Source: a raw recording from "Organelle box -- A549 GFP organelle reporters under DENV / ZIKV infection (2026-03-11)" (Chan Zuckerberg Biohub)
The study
Live A549 human lung adenocarcinoma cells, each well carrying one GFP-tagged organelle marker, were imaged in 3D every 6 h on a spinning-disk confocal: two uninfected wells, one given dengue virus and one given Zika virus per marker.

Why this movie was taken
It is one of 9 dengue fields (well C5) filmed with this marker, alongside 9 Zika and 17 uninfected fields, to allow comparison between conditions; it was not chosen for what it shows and may be uneventful. Left: GFP-tagged EDC4, a P-body marker, as the archive's maximum projection, which may not span the cells' whole depth (gamma 0.7, fixed contrast; brightest parts can saturate). Right: label-free phase of the same field, one plane, reconstructed from brightfield. 0.353 µm per pixel. Four frames, at 0, 6, 12 and 18 h after the first; filming began a few hours after virus was added, dose not given. No channel reports which cells are infected. Cells can move, divide or detach unseen between frames. Bleaching, drift and focus are uncorrected, and fields of one well may overlap.

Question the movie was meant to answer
Do the distribution and brightness of GFP-EDC4, and the cells' number and shape, change over 18 h in the dengue well, and if so, how?

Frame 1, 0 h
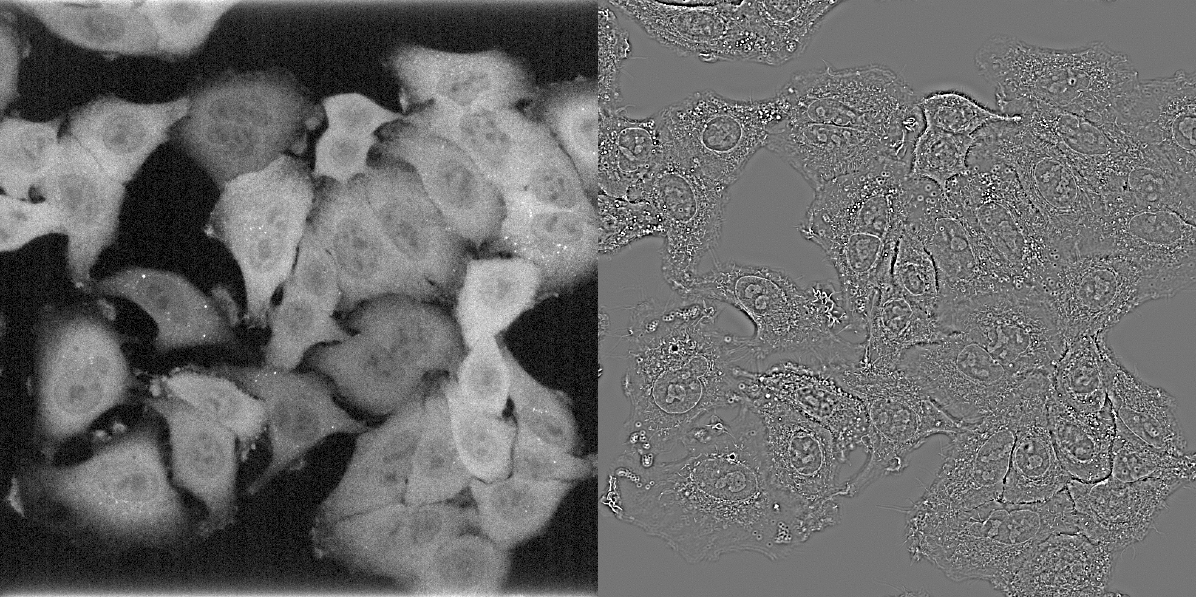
These A549 cells carry GFP-EDC4, a scaffold that helps bring the decapping enzyme DCP2 together with its activators and the exonuclease XRN1, so that mRNAs leaving translation can lose their caps and be degraded. Part of the pool normally condenses with RNA and decay factors into P-bodies, in exchange with soluble protein. Dengue's genome is itself a capped RNA, translated and copied on ER membranes. In other work, its 3′ UTR bound the P-body helicase DDX6, flavivirus RNA stalled XRN1, and flavivirus infection disrupted P-bodies [PMC3939463], so the movie asks whether EDC4 redistributes.

At this point most GFP-EDC4 is diffuse through the cytoplasm. Only some cells show P-body-like puncta, from a few distinct spots in the crescent-shaped cell to small clusters beside the nucleus in others. Nuclei are slightly dimmer and nucleoli darker; some apparent nuclear signal may be cytoplasm projected from above or below. Brightness differs two- to threefold between cells, probably reflecting expression and cell thickness, so it cannot identify infection.

The roughly 40 cells form spread, adherent islands with open substrate between them. At least one broad central cell already appears to have two nuclei. Phase shows intact nuclei with clear nucleoli and no widespread rounding, so there is no obvious cytopathic effect yet, as expected early after virus addition.

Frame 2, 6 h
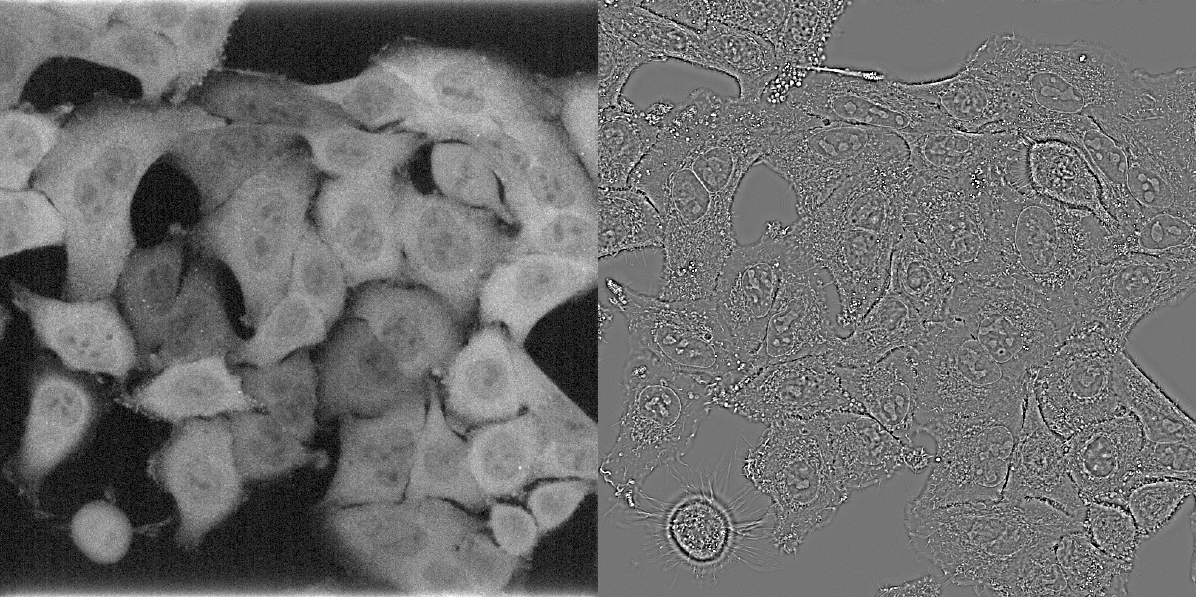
The culture is still growing and spreading: cells have closed much of the open substrate, and nuclei have risen from about 41 to 47, through division, migration or both. Where the crescent-shaped cell lay, two similarly dim cells sit side by side, possibly its daughters; a second dim cell and one at the lower-right margin have likewise given way to pairs, the latter still small and compact. Six unseen hours prevent certainty.

Two neighbouring cells that met at a thin EDC4-poor seam at 0 h are replaced by one broad outline with two touching nuclei and no visible seam. Fusion would explain this, but overlap or a failed division after one cell left could too.

One cell near the island's edge has rounded up, probably the broad, flat cell that occupied that area before. Radiating retraction fibres mark where it was spread, and GFP-EDC4 fills it evenly with no darker nucleus, as expected if the nuclear envelope has broken down. With no obvious blebbing, mitosis is likelier than virus-induced death, but chromosomes are not resolved.

P-body-like puncta are fewer and fainter, with small spots persisting in the first dim pair. P-bodies disperse at mitosis in other work [PMC3534667], but a few mitoses cannot explain a field-wide change; bleaching, focus, thinning or infection could, and puncta also fade in some uninfected fields over this interval. Neighbouring cells stay attached and spread, so there is no widespread cytopathic effect.

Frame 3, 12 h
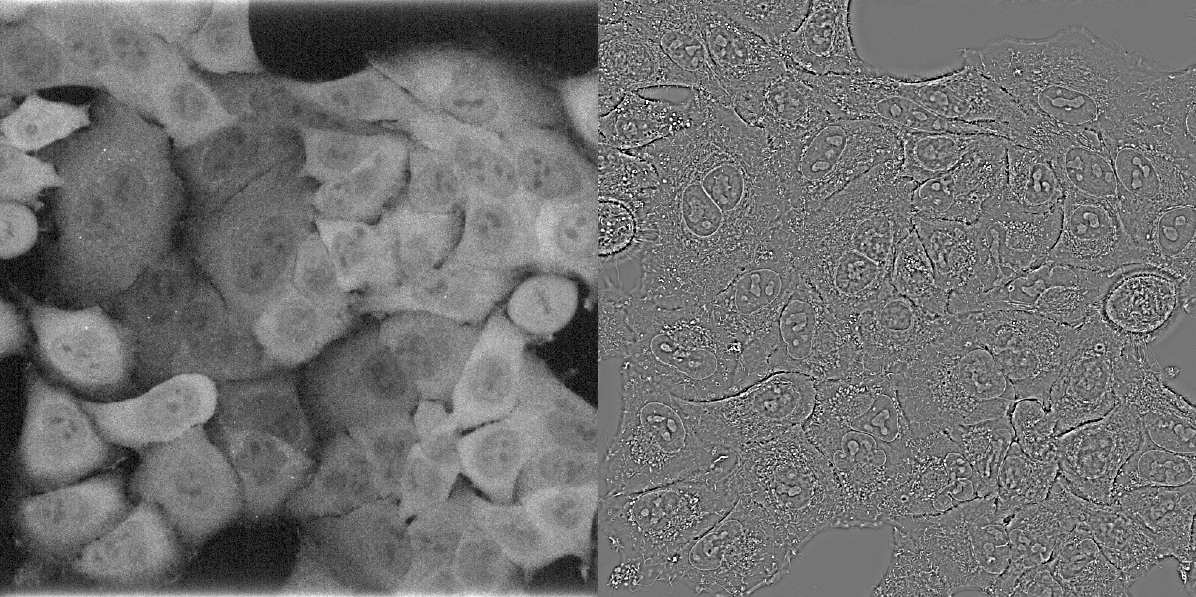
Division continues in this culture. Where the rounded cell stood, two spread cells with intact nuclei now lie side by side, probably its daughters, which strengthens the mitosis reading over virus-induced death. Two other cells have rounded, at opposite edges of the field. In one a thin, EDC4-poor bar crosses the cell, as a metaphase plate excluding the protein would look, though DNA is unlabelled.

The islands have nearly merged as cells divide and spread into the gaps. The broad cell with two nuclei has flattened, and its cytoplasmic signal has fallen by about a quarter, so thinning could explain the loss without EDC4 degradation. A few faint puncta are now scattered around its nuclei.

P-body-like puncta have not vanished elsewhere. A few persist in the dim pair, and one cell below them now has small spots gathered around its nucleus, where few were visible before. This argues against a steady, field-wide loss of P-bodies; their visibility varies cell by cell, perhaps with cell cycle, translation or thickness.

One small wedge-shaped cell, squeezed beside the central cell with two nuclei, has turned coarsely granular in phase while its EDC4 still outlines a nucleus; it may be stressed, but it remains in place. Neither widespread cytopathic effect nor a shared EDC4 response to dengue is evident.

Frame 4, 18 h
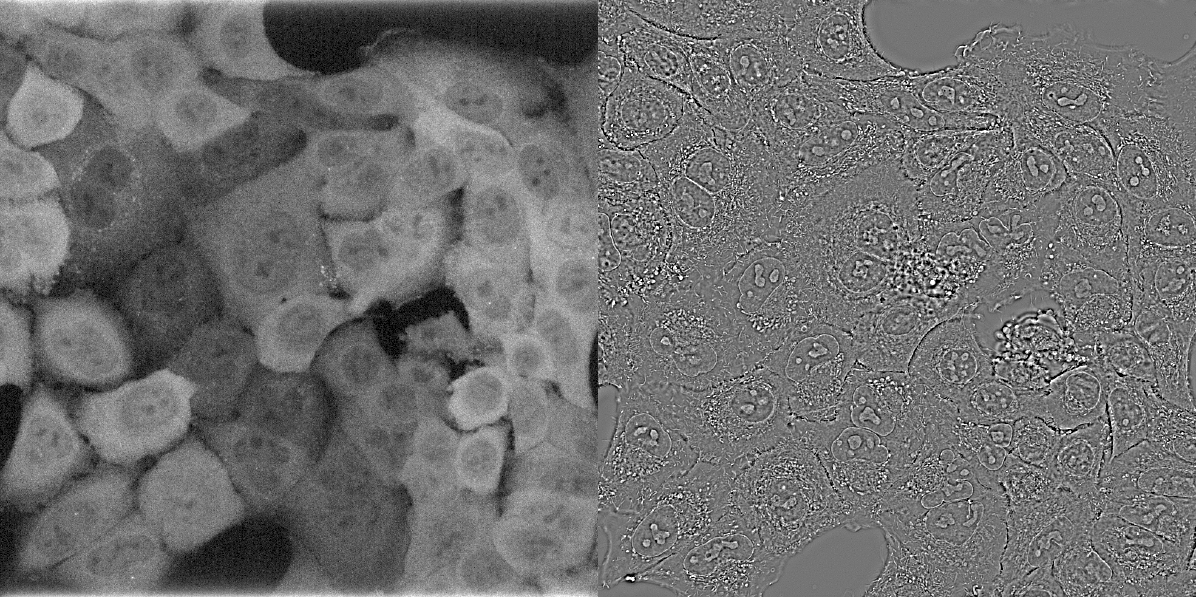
Cell loss now joins growth in this culture. A shrunken, ragged cell of coarse, granular texture sits beside newly exposed substrate. Its irregular outline, unlike the smooth mitotic cells, suggests a dying cell whose collapse or retraction opened the gap, though six unseen hours hide which cell it was. A second granular mass lies where the small wedge-shaped cell was squeezed in; that cell's EDC4 outline and nucleus are gone, so it probably died and left this debris. The bright specks there are therefore doubtful P-bodies. Dengue could be responsible, but so could ordinary death in a crowding layer, and similar granular remains appear in an uninfected field; most neighbours remain spread with intact nuclei. No smooth rounded cells remain. Two nuclei lie where the left-hand one stood, fitting completed division; the right-hand one's place holds small cells that cannot be traced to it.

P-body-like puncta now ring the two nuclei of the broad upper-left cell more clearly than the few faint ones at 12 h. Its nuclei also stand out darker, at about two thirds of the surrounding cytoplasm's signal instead of nearly nine tenths, as expected if less cytoplasm lies over them. Thinning may thus have unmasked puncta; more condensation is possible but not shown. Elsewhere EDC4 stays mostly diffuse, so this field shows growth, limited late damage and no shared EDC4 response.

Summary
EDC4 scaffolds mRNA decapping and exchanges between diffuse cytoplasm and P-bodies, where RNA leaving translation can condense. Dengue could disturb this balance because its capped RNA competes for translation and decay factors.

At 0 h, about 40 spread cells held mostly diffuse EDC4, with puncta in only some. By 6 h the islands had expanded, and one rounded cell filled evenly with EDC4. By 12 h two spread cells stood in its place, supporting mitosis, and another rounded cell showed an EDC4-poor bar resembling a metaphase plate. Puncta were sparse at 6 h, then showed around a nucleus at 12 h and, most clearly at 18 h, around both nuclei of a broad cell that had thinned.

By 18 h cells nearly filled the field, but one ragged, granular cell had collapsed beside a new gap, and a small wedge-shaped cell, granular at 12 h, had given way to debris. Growth outweighed damage.

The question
The movie answers the question partly. EDC4 stayed mainly diffuse in all four frames, with no shared gain or loss of P-bodies that can be tied to virus. Its typical brightness over cells fell by about a fifth, against roughly 6–13% in four uninfected fields and one other dengue field. Yet the field's summed signal hardly changed while cell cover grew from about 60% to 82%, so spreading and thinning can explain much of the dimming; bleaching and focus may add to it. Puncta also became harder to find over 18 h in the uninfected fields. Nuclei rose from about 41 to 62, with migration contributing an unknown share. Most cells stayed spread; rounding at 6 and 12 h looks mitotic, and clear damage appears only at 18 h. Similar granular remains occur in an uninfected field, so without an infection marker none of this can be assigned to dengue.

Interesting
First, puncta ring both nuclei of one broad cell at 18 h, with fainter ones at 12 h. A broad cell with two nuclei in an uninfected well has stronger perinuclear puncta from its first frame, so infection is not needed; thinness may simply reveal them. I am fairly confident of the puncta but not of the cause. Staining for DDX6, G3BP1 and dengue RNA or envelope protein, with a puromycin translation assay and cell-thickness measurements, would separate these.

Second, that cell's two nuclei first touch at 6 h, where two cells had met at a visible seam at 0 h. Fusion fits, but overlap or failed cytokinesis after an unseen move could mimic it. A central cell had two nuclei from 0 h, as do cells in uninfected fields. I am moderately sure of the nuclei, not their origin. Membrane and DNA labels, filmed every few minutes, would test it.

Third, the rounded cells at 6 and 12 h show smooth EDC4 without clear puncta, consistent with P-body dissolution in mitosis, reported in other human cells [PMC3534667]. Confidence is low, because thick, bright cells hide small spots. Fast 3D imaging with a DNA marker would follow puncta through division.

